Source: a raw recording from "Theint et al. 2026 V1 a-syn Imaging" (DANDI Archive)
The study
Lewy body dementias involve alpha-synuclein aggregates in cortical neurons and impaired visual perception. The authors injected primary visual cortex (V1) of Thy1-jRGECO1a mice with alpha-synuclein pre-formed fibrils, which seed aggregates, or a control solution, and imaged the awake mice through a cranial window over the following months.

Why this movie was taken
It is one of many recordings collected to compare spontaneous and visually evoked activity. Here an awake, head-fixed mouse faces a black screen 2 months after injection; the file does not say which injection it had. Two-photon imaging of upper-layer V1 shows the red calcium indicator jRGECO1a, which brightens in neurons and their processes when they fire; aggregates are not reported. Left: fluorescence. Right: same field, rise above each pixel's 30th percentile in this clip, black 0% to white +103%; faint flickering grain is photon noise. The clip is a 59.6 s excerpt (raw frames 1511-2110 of 3000), four raw frames averaged per frame, about 0.4 s apart, so fast events are blurred. Frames were aligned; motion in depth remains and bleaching is uncorrected. Pixels are 1.1 µm, each panel roughly 410 µm wide; the view may be rotated or mirrored.

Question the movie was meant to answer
Which neurons in the field are active without a visual stimulus, how often, and are they active together or separately?

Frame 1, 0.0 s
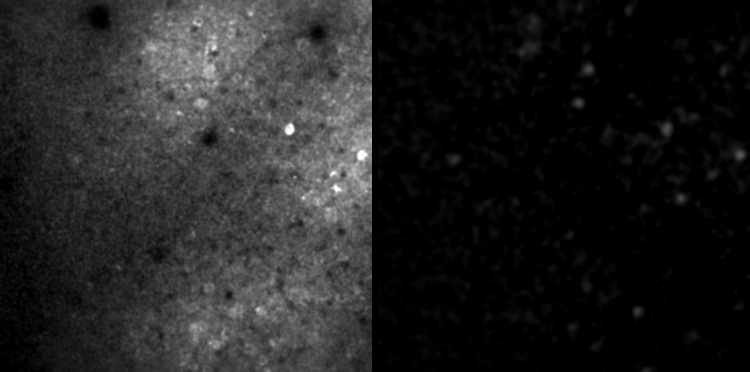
Upper-layer V1 is a dense mesh of excitatory pyramidal neurons and inhibitory interneurons, embedded in neuropil of dendrites and axons and fed by vessels, probably the larger dark round gaps here. The Thy1 promoter drives jRGECO1a mainly in pyramidal cells. When one spikes, voltage-gated channels admit calcium, which binds the indicator and brightens it within tens of milliseconds; as calcium is cleared the signal halves in roughly 0.1-0.2 s in V1 of such mice (PMC6181368), so a signal lasting many samples implies continued spiking. Even with a black screen, recurrent, thalamic and arousal-related inputs keep awake V1 active. The recording asks which cells fire on this internal drive, and whether they do so together, a balance that synuclein aggregates could disturb, though this animal's injection is unknown.

At the start the network is quiet. A handful of scattered cell bodies sit modestly above their own baselines, while the neuropil shows no broad rise, arguing against a population-wide event. Several raised spots match visible cells, including two very bright, evenly filled ones. They reach the top of the display, so the filling may only be clipped brightness; high expression or high cytoplasmic calcium would do this. Indicator in the nucleus is less likely, because jRGECO1a carries a nuclear export signal and nuclear filling was not seen after months of expression in V1 (PMC4846379). One frame cannot separate new transients from decaying ones.

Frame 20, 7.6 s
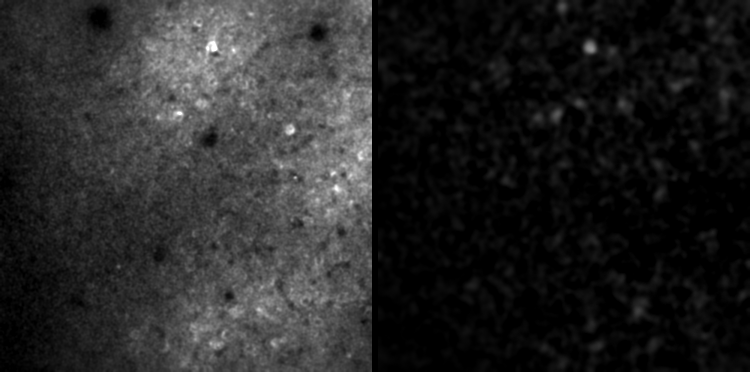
The network fires in brief episodes separated by lulls, and each episode recruits a different small group of neurons. Around 1.2 s several cells brighten together over a slight rise in the neuropil, led by one next to a small dark gap, which roughly doubles its fluorescence and stays raised until about 3.6 s. By 2.4 s other cells, some far across the field, are up too. The field is nearly silent at 4.0 s, but at 4.4 s the more central of the two very bright cells fires almost alone. At 5.6 s about ten neurons rise at once over the broadest neuropil rise so far, and nearly all are down 0.4 s later. A different mixed group lights up at 6.4-6.8 s. Now most of those have faded and the first cell is active again; it also joined at 5.6 s, so it fires at least three times in about 6 s.

Partly shared timing with changing membership suggests a common input, perhaps arousal or movement, raising excitability while local synapses and inhibition decide which cells spike. Motion in depth could add to the broad rise, but not easily to isolated cells.

The more central very bright cell peaks near 2.4, 4.4 and 6.4 s, so it is probably firing on top of a high baseline.

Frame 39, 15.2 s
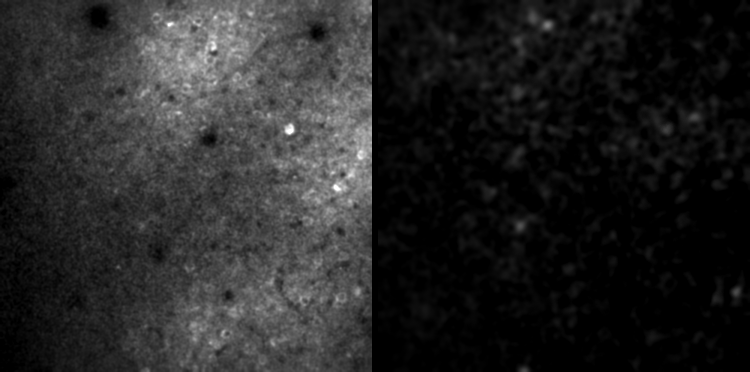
The network keeps changing which cells fire, but some neurons fire on their own as well as in groups. At 8.0 s a cell beside the central dark gap leads a shared episode over raised neuropil, and others more than 100 µm away peak 0.4 s later. At 8.8 s the central very bright cell and a cell above the central dark gap are up; by 10.0 s both have faded and two nearby cells low in the field dominate. Those two are back near baseline 1.2 s later, as expected after brief firing and calcium clearance.

The brightest pair comes at 11.2 s: the central bright cell and the cell touching it fire together, with cells near the field edge. The touching cell stayed low at 8.8 s, so the two probably share some input, but not all.

At 12.0 s a cell near the lower border leads another shared episode of about ten neurons. It fades in steps through 12.8 s, when the population is nearly silent, and is almost at baseline by 13.2 s, while the central bright cell fires over low neuropil. The lower-border cell fires a second burst at 14.0 s with few companions and is off now, implying drive from its own inputs. This qualifies my earlier note: lulls are not silent for every cell.

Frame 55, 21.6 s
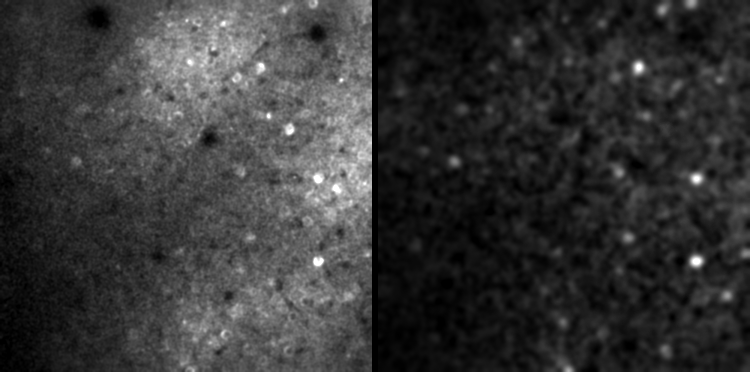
The network produces two shared episodes with largely different leading cells. At 16.4 s scattered neurons fire together, including the cell above the central gap and the one touching the central bright cell. Most fade by 17.2 s, as expected after brief spiking.

At 18.4 s, with neuropil at its lowest, the central bright cell fires almost alone. Its touching neighbour had fired without it two seconds earlier, so private synaptic drive can separate even adjacent cells.

A weaker, patchy group appears at 19.6 s. Two of its members fade, then join a third as the strongest responders now, over a broad neuropil rise. That suggests widespread input catching some already excitable cells, perhaps during arousal, though motion in depth could add to the background.

One correction: at 17.2 s the central bright cell dims to a faint ring, so its high baseline is not fixed and probably includes sustained activity, unless it briefly shifted out of focus.

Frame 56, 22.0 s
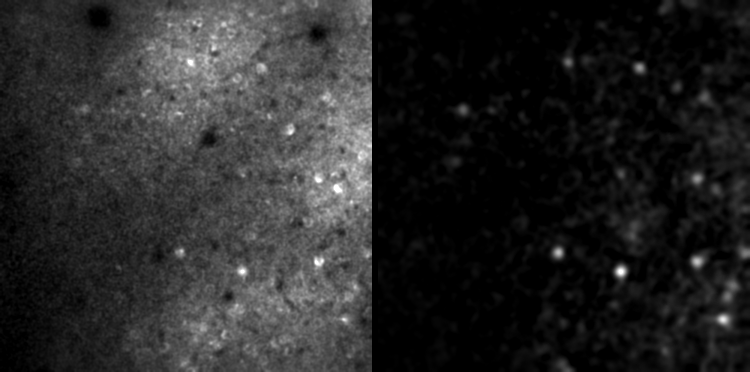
The leading group changes within 0.4 s, but probably not through firing alone. The three strongest responders of the last frame fall to roughly half their rise, a plausible pace for jRGECO1a as neurons stop spiking and pump calcium out. Meanwhile two cells about 70 µm apart low in the field, and another near the lower edge, become prominent. Spiking could brighten them this fast, and shared input could recruit them together.

However, the neuropil rise collapses across most of the field, and several ring-shaped cells lose their outlines while new dark cell-sized gaps appear. Calcium clearance does not rearrange anatomy, so the tissue probably shifted in depth, perhaps as the animal moved, exchanging some cells for others in the focal plane. The new trio therefore cannot yet be counted as a firing group.

This weakens my reading at 21.6 s: that broad neuropil rise may owe more to focus than to widespread synaptic input.

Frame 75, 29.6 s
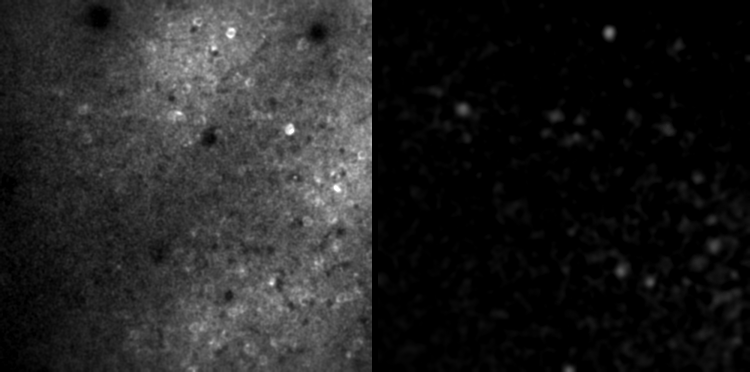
The network runs through a rapid sequence of small episodes with different leaders, then falls nearly quiet again. First the low-field trio fades in place over two or three samples, two members in nearly identical steps and the third peaking 0.4 s later. That pace fits calcium clearance, so the trio probably did fire together. At 22.8 s an upper-field cell leads a new scattered group; a cell below and beside the central dark gap belongs to it and stays raised at 23.2 s when most others have faded, so private drive prolongs its firing.

By 24.4 s a ring-shaped neuron in the upper field leads a scattered group, including a neighbour roughly 30 µm away. The neighbour is prominent again at 26.4 and 27.2 s while the leader is weaker: they share some input, not all.

The strongest event is at 26.0 s: two low-field neurons about 110 µm apart, both already rising, saturate the display together. One falls by more than half within 0.4 s while the other stays high, so a common onset is followed by different firing.

At 28.0 s three upper-field neurons dominate over raised neuropil and then fade nearly in step over two or three samples. The tissue probably shifted in depth as they appeared, but that orderly fade favours shared firing over a brief passage through focus.

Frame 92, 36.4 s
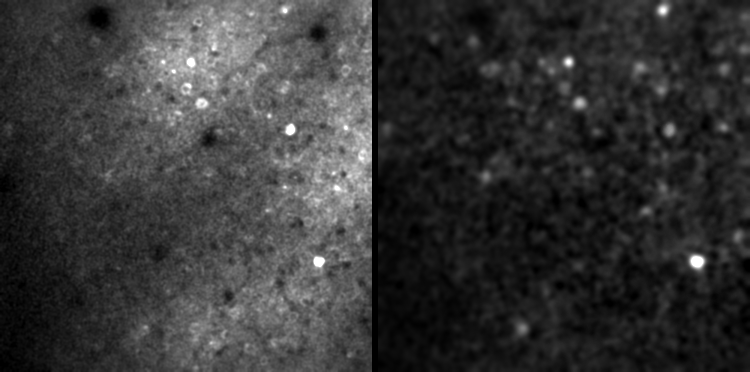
The network runs through small, mostly separate episodes, then brightens broadly. At 30.4 s a scattered group in the upper field peaks together, including a neuron beside the central gap, while the central very bright cell is only a faint ring. Most are fading by 30.8 s, when two other upper-field cells peak instead. The central cell then saturates the display from 31.2 to 32.0 s over low neuropil, dims, and rises to a similar height from 35.2 s, again with the neuropil low. Its synaptic drive is thus largely independent of any field-wide event, and its bright state is built partly from repeated transients.

Now a neuron in the lower right becomes the strongest responder, while several upper-field cells brighten and the neuropil lifts across the field. The lower-right cell was a weakly raised ring at 35.2 s and climbed over the next three samples, so building spike output is likelier than a new cell entering focus. The shared rise could reflect arousal-related input, but some rings and dark gaps also change, so movement in depth probably contributes; not every brightened cell counts as co-active.

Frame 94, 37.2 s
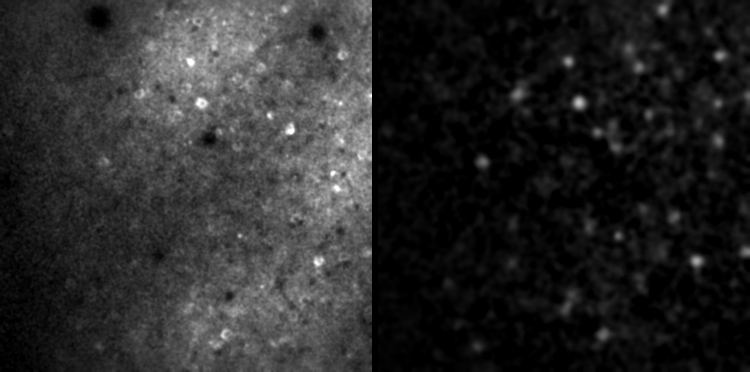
The shared episode breaks up within 0.8 s, and its strongest cells peak at different times. The lower-right neuron steps down from its peak over two successive samples while keeping its position and regaining a ring outline, as expected when spiking stops and calcium is pumped out of the cytoplasm. The neuron above the central gap is only moderately raised at first, peaks at 36.8 s as the lower-right cell dims, and is now fading itself. These two cells, roughly 200 µm apart, could share a slow rise in excitability, but their spiking probably follows separate local inputs; a single pair of offset peaks does not show that one drives the other.

The neuropil rise falls away while a ring in the upper field disappears and others emerge nearby, so movement in depth probably contributes. That weakens the arousal reading at 36.4 s, and the modest new responders cannot yet be counted as a firing group.

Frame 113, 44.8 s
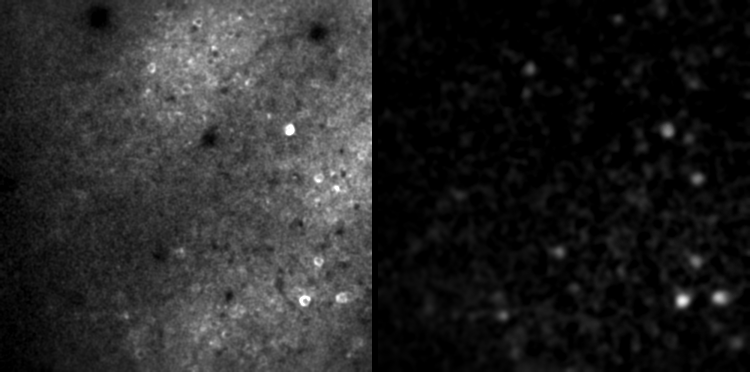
The network moves through several small episodes with different leaders, then hands activity to a local group in the lower right. At 38.0 s the neuropil lifts broadly, with movement in depth probably contributing. Two upper-field neurons about 80 µm apart and a neuron at the lower-right edge keep rising to 38.4 s as the neuropil falls, so all three probably fire; by 39.6 s they have faded and other cells lead. The field is nearly silent at 41.2 s, except for a low-field neuron, then a scattered group brightens over raised neuropil at 42.4 s.

Two ring-shaped neurons about 40 µm apart, below the earlier lower-right leader, then become active. One is up from 43.2 s and the other jumps at 43.6 s; they dip out of step, then strengthen together now while the neuropil is low. Repeated spiking driven by local or shared synaptic input is likelier than a field-wide rise in excitability, but their firing is not identical.

The central very bright cell is also raised now, with a neuron about 60 µm away; both were up at 39.6 s. However, the very bright cell's strongest peaks, at 42.8 and 44.0 s, leave that neuron only weakly raised, so the pair is not a dependable ensemble.

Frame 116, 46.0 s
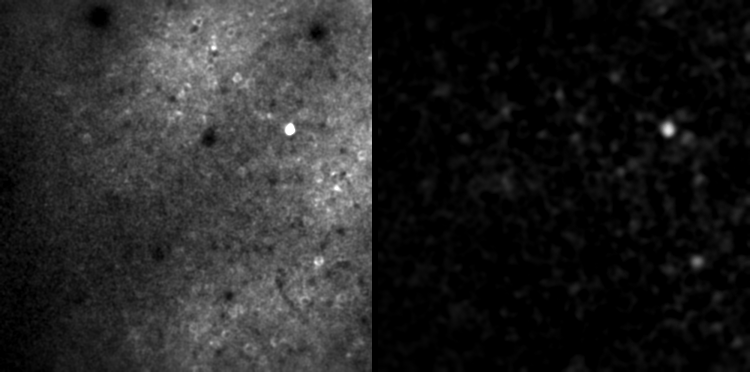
The lower-right pair ends its episode and activity passes back to the central very bright cell. Both paired neurons fade while keeping their ring outlines in place, as expected when spiking stops and calcium is pumped out. The first nears baseline by 45.6 s, while the second is still moderately raised and falls by 46.0 s. The two may share input, but their firing or calcium clearance differs.

Two neurons about 15 µm apart, roughly 65 µm from the very bright cell, light up together at 45.2 s and fade over the next two samples. Local shared drive could explain this. The very bright cell and the earlier lower-right leader both dim at that moment and then return, but gaps and vessels stay as they were, so pauses in firing are likelier than a depth shift, and the pair is a reasonable candidate for co-firing.

The very bright cell then strengthens while a close neighbour fades, again separating nearby cells. The neuron about 60 µm away that was raised with it at 44.8 s is now only weakly raised, further evidence against a stable pairing.

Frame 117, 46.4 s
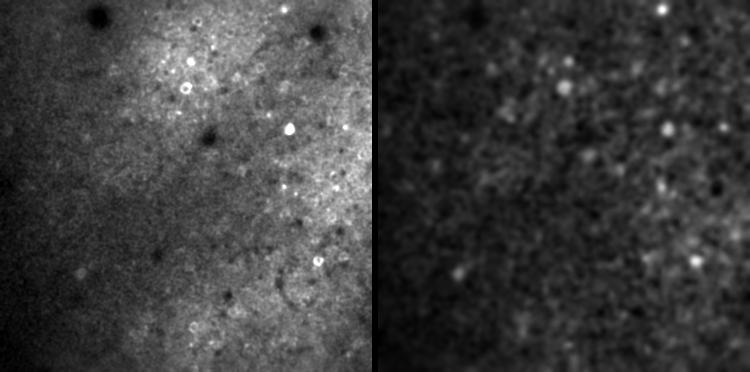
The network switches within one 0.4 s sample from near silence, with the central very bright cell leading, to a field-wide rise, but only part of this looks like neurons firing together. The lower-right neuron, probably the leader from 36.4 s, is the most convincing: it was already moderately raised, keeps its position and strengthens into a bright ring, as expected if further spikes load its cytoplasm with calcium. A ring-shaped neuron in the upper field, faintly visible before, also brightens in place. The central very bright cell declines slightly as they rise, so its firing again follows its own timing.

The neuropil rise could reflect shared synaptic drive, perhaps during arousal. However, several low-field rings vanish, another appears nearby, and a small bright spot near the right edge dims against the general rise. Tissue movement in depth therefore probably contributes, and newly visible cells, including those at the upper edge and lower left, cannot yet be counted as co-active.

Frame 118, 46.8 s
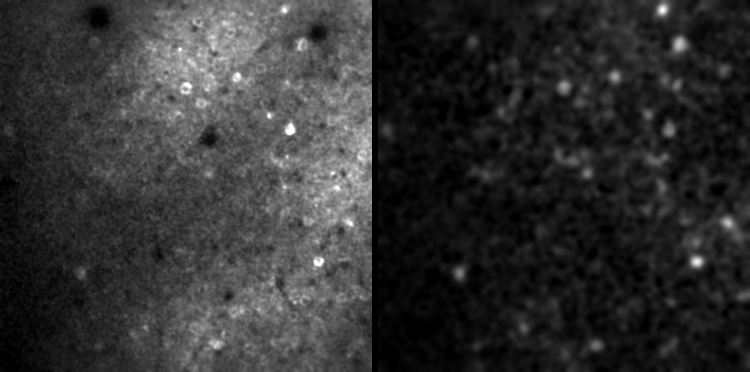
The field-wide rise falls to about half within 0.4 s, but several neurons stay active as the neuropil falls, so their calcium signals do not simply follow the background. The lower-right neuron holds its high level in place, probably through continued spiking, because residual calcium alone would have faded. The central very bright cell and the upper-field ring-shaped neuron both decline, as expected if spiking slows and calcium is pumped out.

A compact bright cell just above that ring-shaped neuron also drops by more than half. This indicator halves in 0.1-0.2 s in Thy1 mice (PMC6181368), so calcium clearance can explain the drop without another change of focus. A ring emerges beside the upper-right dark gap while that gap and the vessel beside it stay in place, so firing is plausible there too. A neuron between the upper-field ring and this gap is a better candidate still, since its faint outline was already there before it brightened.

One revision: the upper-edge and lower-left cells persist through this change, making their activity at 46.4 s more credible than I allowed.

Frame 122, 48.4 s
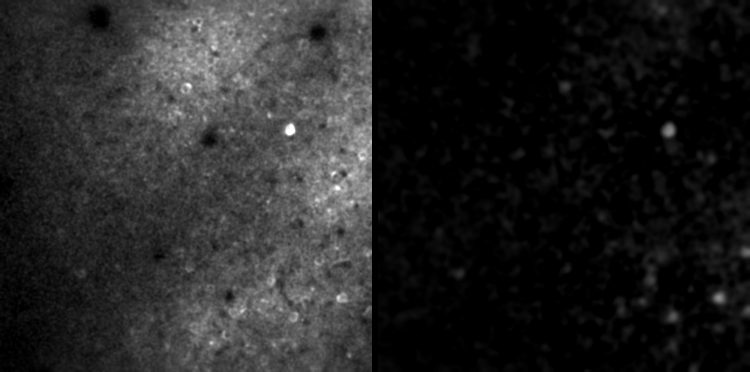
The network passes activity through a staggered sequence of neurons, then falls nearly quiet. The neuron I flagged between the upper-field ring and the upper-right gap peaks at 47.2 s, along with the central very bright cell, which supports reading its earlier rise as firing. The upper-field ring-shaped neuron, roughly 60 µm away, peaks 0.4 s later. All three strengthen in place while the neuropil falls or stays low, so spiking is likelier than a field-wide rise. Shared drive could raise their excitability, but their offset peaks again point to separate local inputs, and one sequence cannot show that one cell drives another.

The neuron at the lower-right edge, which also fired at 38.4 s, is raised at 47.6 s, roughly doubles its fluorescence at 48.0 s and is down to about a third of that rise now. The lower-right neuron fell by nearly half at 47.2 s. Both falls are no faster than calcium clearance allows with this indicator, and the vessels and dark gaps keep their places, so ending bursts explain them without a change of focus. The very bright cell is up again, probably through renewed firing.

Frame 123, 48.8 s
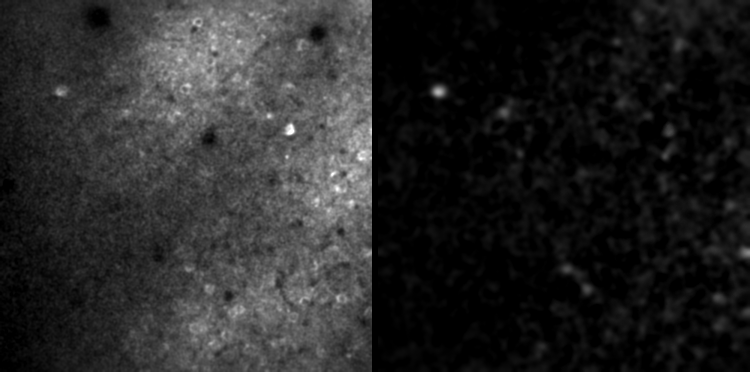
Activity passes from the central very bright cell to a neuron about 250 µm away in the upper left, now the strongest responder in an otherwise nearly quiet network. That neuron was indistinguishable from dim neuropil 0.4 s ago. A burst from a low resting calcium level could reveal it this fast, and so could its arrival in the focal plane; one sample does not exclude either, but the vessel and the ring beside the upper-right gap are both still in place, so firing is likelier.

The very bright cell and two lower-right neurons fade together, as calcium clearance would produce if their spiking stopped at about the same time. A neuron at the lower-right edge stays raised, so sustained firing is plausible there.

Two low-field neurons about 30 µm apart rise modestly. One was already a faint ring, making it the better candidate for firing; their apparent pairing is not yet secure.

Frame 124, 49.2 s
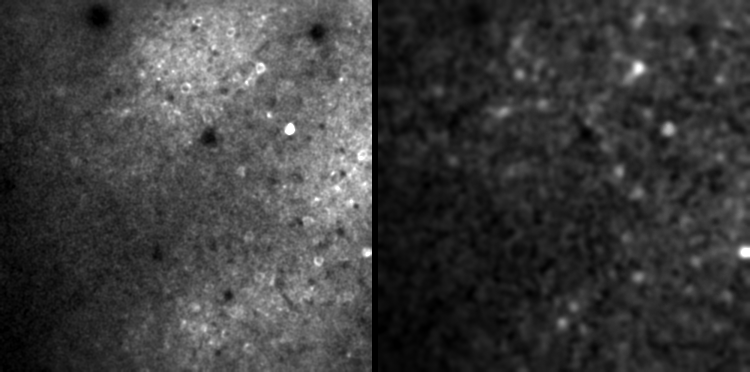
The network brightens broadly within 0.4 s, and the neuron at the lower-right edge offers the best evidence of real firing. It was already raised and now strengthens sharply in place, as expected if further spikes add calcium before the earlier load is pumped out. The central very bright cell also rises again at a fixed position, probably through renewed spiking, though better focus could help.

An upper-field ring-shaped neuron, roughly 240 µm from the edge cell, becomes a strong responder, with an elongated signal beside it that could be a dendrite or a neighbouring cell. It was not distinct 0.4 s ago, so firing and arrival in focus both remain possible.

The upper-left leader fades into the brightening neuropil. Such a fall is within the reach of calcium clearance, since this indicator halves in 0.1-0.2 s in Thy1 mice (PMC6181368), so a short burst remains its simplest explanation. Several low-field rings become harder to see, so some movement in depth may contribute to the neuropil rise. The low-field pair does not persist, weakening its case for co-firing.

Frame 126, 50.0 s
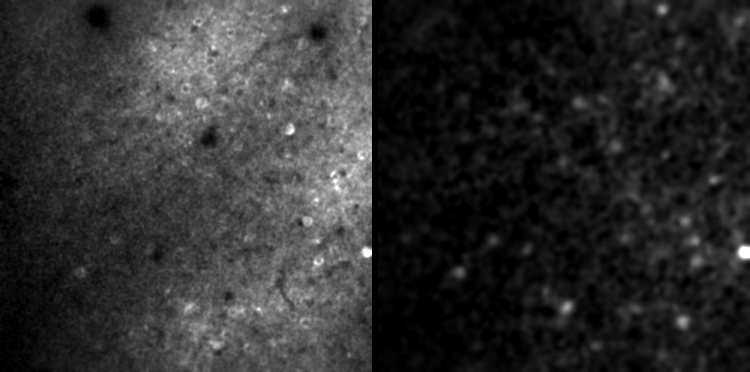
The broad rise lasts one more sample and then drains away, while the neuron at the lower-right edge keeps firing through the decline. It stays at or above the top of the display range as the neuropil falls, so repeated spiking on its own synaptic drive is likelier than a field-wide rise.

The cells carrying the rise change within 0.4 s. At 49.6 s the upper-field ring-shaped neuron has already dropped by about a third, and the elongated signal beside it fades with it, as expected from calcium clearance. The cell above the central gap, an upper-edge cell and the lower-right neuron, about 55 µm from the edge cell, instead peak in that sample, then fade while the first and last keep their ring outlines. A second set of neurons firing 0.4 s after the first fits this, although the tissue probably also shifted slightly in depth.

The neuropil is still moderately raised now, so the network is not yet quiet. The central very bright cell dims to a partial ring, probably because its spiking has stopped. Two low-field cells now stand out, but one sample cannot show they fired together.

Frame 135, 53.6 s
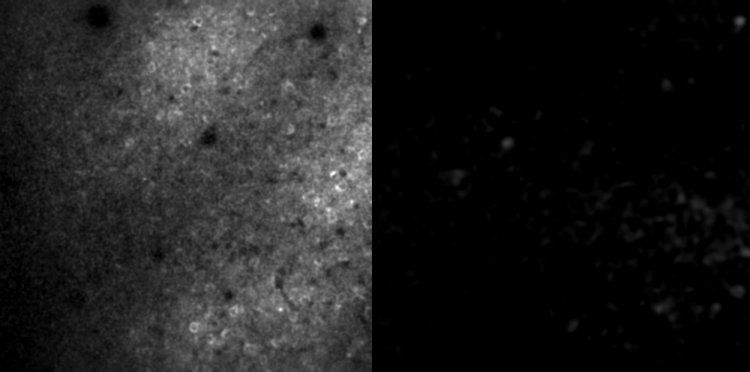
The network hands activity to a cluster at the lower right, then falls to its quietest state so far. The lower-right edge neuron fades to a moderate rise by 51.2 s, then climbs back to the top of the display range by 52.4 s, so it probably fires a second burst rather than one long train. A neuron roughly 55 µm away is already raised at 51.2 s, peaks at 52.0 s and declines in place over the next samples, slowly enough that spiking probably tapers rather than stops. A third peaks weakly at 52.4 s. Local shared drive could recruit all three, but their courses differ.

A cell in the upper-right corner stays raised almost throughout, and the central very bright cell remains a dim ring, so this drive is not field-wide. Around 51.2 s, a cell just below the central gap and another at the lower left also fire briefly.

By 53.6 s the neuropil drops below its usual floor almost everywhere. The edge cell comes down in two steps, as calcium clearance predicts, and vessels and gaps hold their places, so reduced synaptic drive is a sufficient explanation; a slight shift in depth cannot be excluded.

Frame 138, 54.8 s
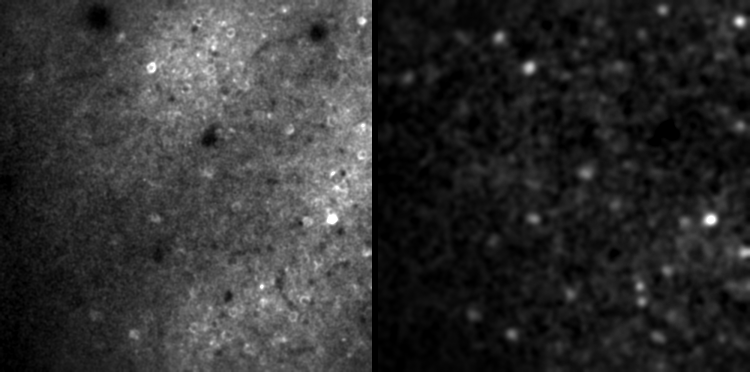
The network comes out of its near silence within 0.8 s, and the first neurons to fire do so before the field brightens. The cell in the upper-right corner strengthens sharply by 54.0 s, and the lower-right edge neuron, roughly 250 µm away, begins to climb, while the neuropil is still at its floor. Both are raised at 54.4 s and remain high, so sustained spiking is likely. They may share an input, but one coincidence cannot show it.

At 54.4 s the neuropil lifts everywhere, and the neuron about 55 µm from the edge cell that peaked at 52.0 s goes from indistinct to saturated again, a second strong burst. Now more neurons are clearly above their surroundings than in any earlier sample, about 15 of some 170 identifiable cells. Vessels and dark gaps stay in place through this rise, so it is the clip's best case of loose co-activation rather than refocusing.

An upper-field ring-shaped neuron strengthens in place between 54.4 s and now. A cell in the middle of the field fades to about a third over the same step, so individual timing still differs within the shared rise.

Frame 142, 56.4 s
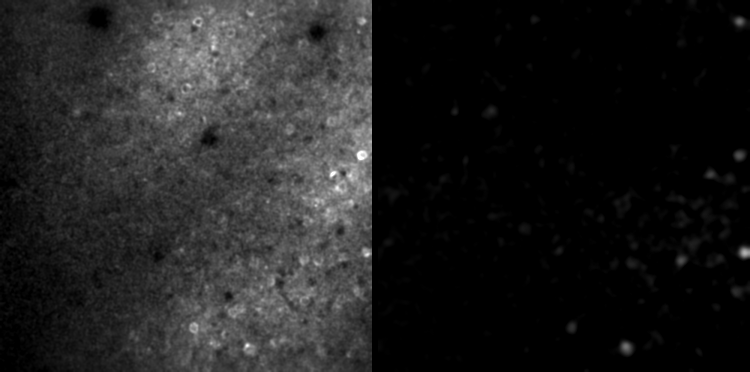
The network loses its shared rise and hands the lead to the lower-right edge neuron, which fires against the trend. That cell dims to a modest level at 55.2 s, then saturates the display by 55.6 s while the neuropil is low, holds through 56.0 s and is only partly down now. Renewed spiking on its own synaptic drive fits best. Its neighbour about 55 µm away, saturated at 54.8 s, falls steeply at first, then more slowly, leaving a ring in place, so the two do not burst together this time.

At 56.0 s a low-field neuron about 170 µm from the edge cell brightens sharply, and the upper-field ring-shaped neuron, weak since 55.2 s, rises again. The upper-right corner cell also strengthens. Shared input could contribute, but the edge cell was already leading.

The neuropil then drops below its usual floor, as at 53.6 s, with vessels and gaps unchanged, so a brief fall in synaptic drive is likelier than a change of focus. The low-field neuron is down to about a third of its rise, consistent with calcium clearance after a brief burst.

